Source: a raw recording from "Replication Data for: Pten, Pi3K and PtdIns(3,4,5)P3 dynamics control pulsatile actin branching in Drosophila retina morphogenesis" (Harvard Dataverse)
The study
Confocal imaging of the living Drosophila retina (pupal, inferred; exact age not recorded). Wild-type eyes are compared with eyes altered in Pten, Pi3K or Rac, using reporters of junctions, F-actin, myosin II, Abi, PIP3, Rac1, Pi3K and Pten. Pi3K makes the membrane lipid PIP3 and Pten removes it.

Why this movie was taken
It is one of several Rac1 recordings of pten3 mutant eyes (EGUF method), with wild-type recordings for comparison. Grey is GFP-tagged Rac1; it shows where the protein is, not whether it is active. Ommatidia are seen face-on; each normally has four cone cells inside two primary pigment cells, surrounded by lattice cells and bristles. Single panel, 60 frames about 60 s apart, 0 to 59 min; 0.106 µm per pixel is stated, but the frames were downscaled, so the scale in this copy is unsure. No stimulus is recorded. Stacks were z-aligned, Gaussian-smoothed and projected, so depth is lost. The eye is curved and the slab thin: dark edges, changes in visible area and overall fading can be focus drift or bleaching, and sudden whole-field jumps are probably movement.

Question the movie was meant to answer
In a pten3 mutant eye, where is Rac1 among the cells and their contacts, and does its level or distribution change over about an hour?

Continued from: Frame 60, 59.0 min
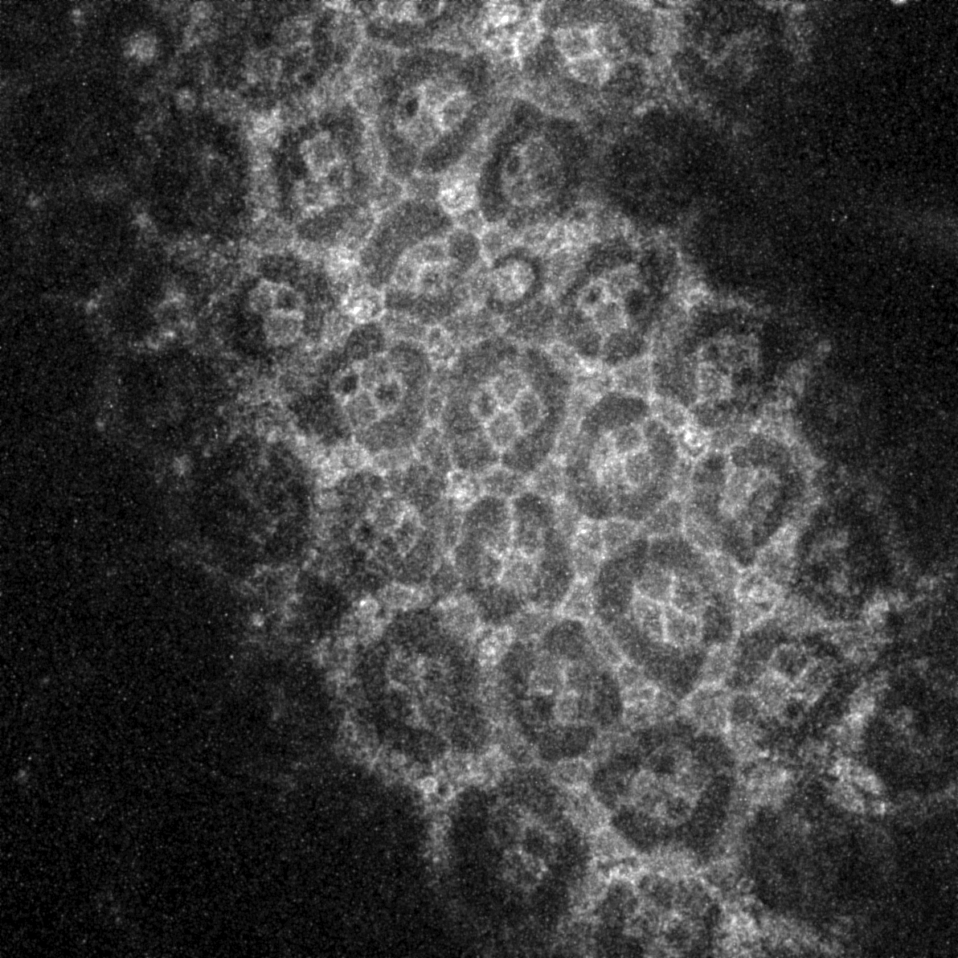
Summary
The pupal retina is an epithelium in which cone cells, primary pigment cells and lattice cells hold their shapes by balancing adhesion and actomyosin tension against branched actin. Active Rac1 promotes branched actin through WAVE. Pten loss should raise PIP3, which in other cells binds and regulates Rac activators such as P-Rex1 (PMC4813545), but neither PIP3 nor Rac1 activity is visible here.

From 0 to 59 min, Rac1 stays high at cone-cell contacts and in lattice cells, especially at corners and bristle groups, and low in primary pigment cells. Several cone-cell contacts soften in the first 6 min and remain soft to about 14 to 22 min; some sharpen again by 30 min, together with lattice outlines, which then stay distinct. Single contacts also look sharper or blurrier from minute to minute, but these differences do not persist into the next image, and the contacts are present in every five-minute average. The slower changes probably reflect sampled depth at least in part. From about 20 min the centre dims, losing about a quarter of its displayed signal by the end, with cone, primary and lattice cells falling nearly in step. The left flank and lower margin fade more, probably through tilt.

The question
The movie answers this partly. Location is clear throughout: Rac1 is enriched where cone cells meet and in the lattice, and lower in primary pigment cells. Two wild-type recordings show the same division, so it is not caused by losing Pten. Over the hour its distribution among cell types hardly changes and no synchronised pulse is seen. Its signal declines, but the wild-type recordings fade by about a third or more, so this is not evidence of a mutant-specific loss. Short or small local pulses could be hidden by image noise and depth shifts. The movie cannot show whether Rac1 is active, and subtle differences from wild type need matched measurements.

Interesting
First, primary pigment cells look Rac1-poor throughout, as they do in wild type. They may contain less Rac1, or simply have less membrane in the slab. I am confident of the contrast, not its cause. Full-depth stacks with a membrane marker and an endogenous Rac1 tag would test it.

Second, one upper cone group, beside the compact Rac1-rich profile, shows three cells throughout, while the normal ommatidium has four (PMC2737617) and its central neighbours show four. I am fairly sure of three in this slab, but less sure that a cell is missing, and cannot attribute it to Pten loss from one case. A junction marker through the full depth, counted in many mutant and wild-type ommatidia, would test it.

Third, small Rac1-poor spots recur in the same cone cells, most clearly in an upper ommatidium through the whole hour. They could be vacuoles, other large organelles or a different depth of that cell. Similar dark cone-cell interiors occur in wild type, so they are not specific to Pten loss. Endosome and membrane markers would identify them.

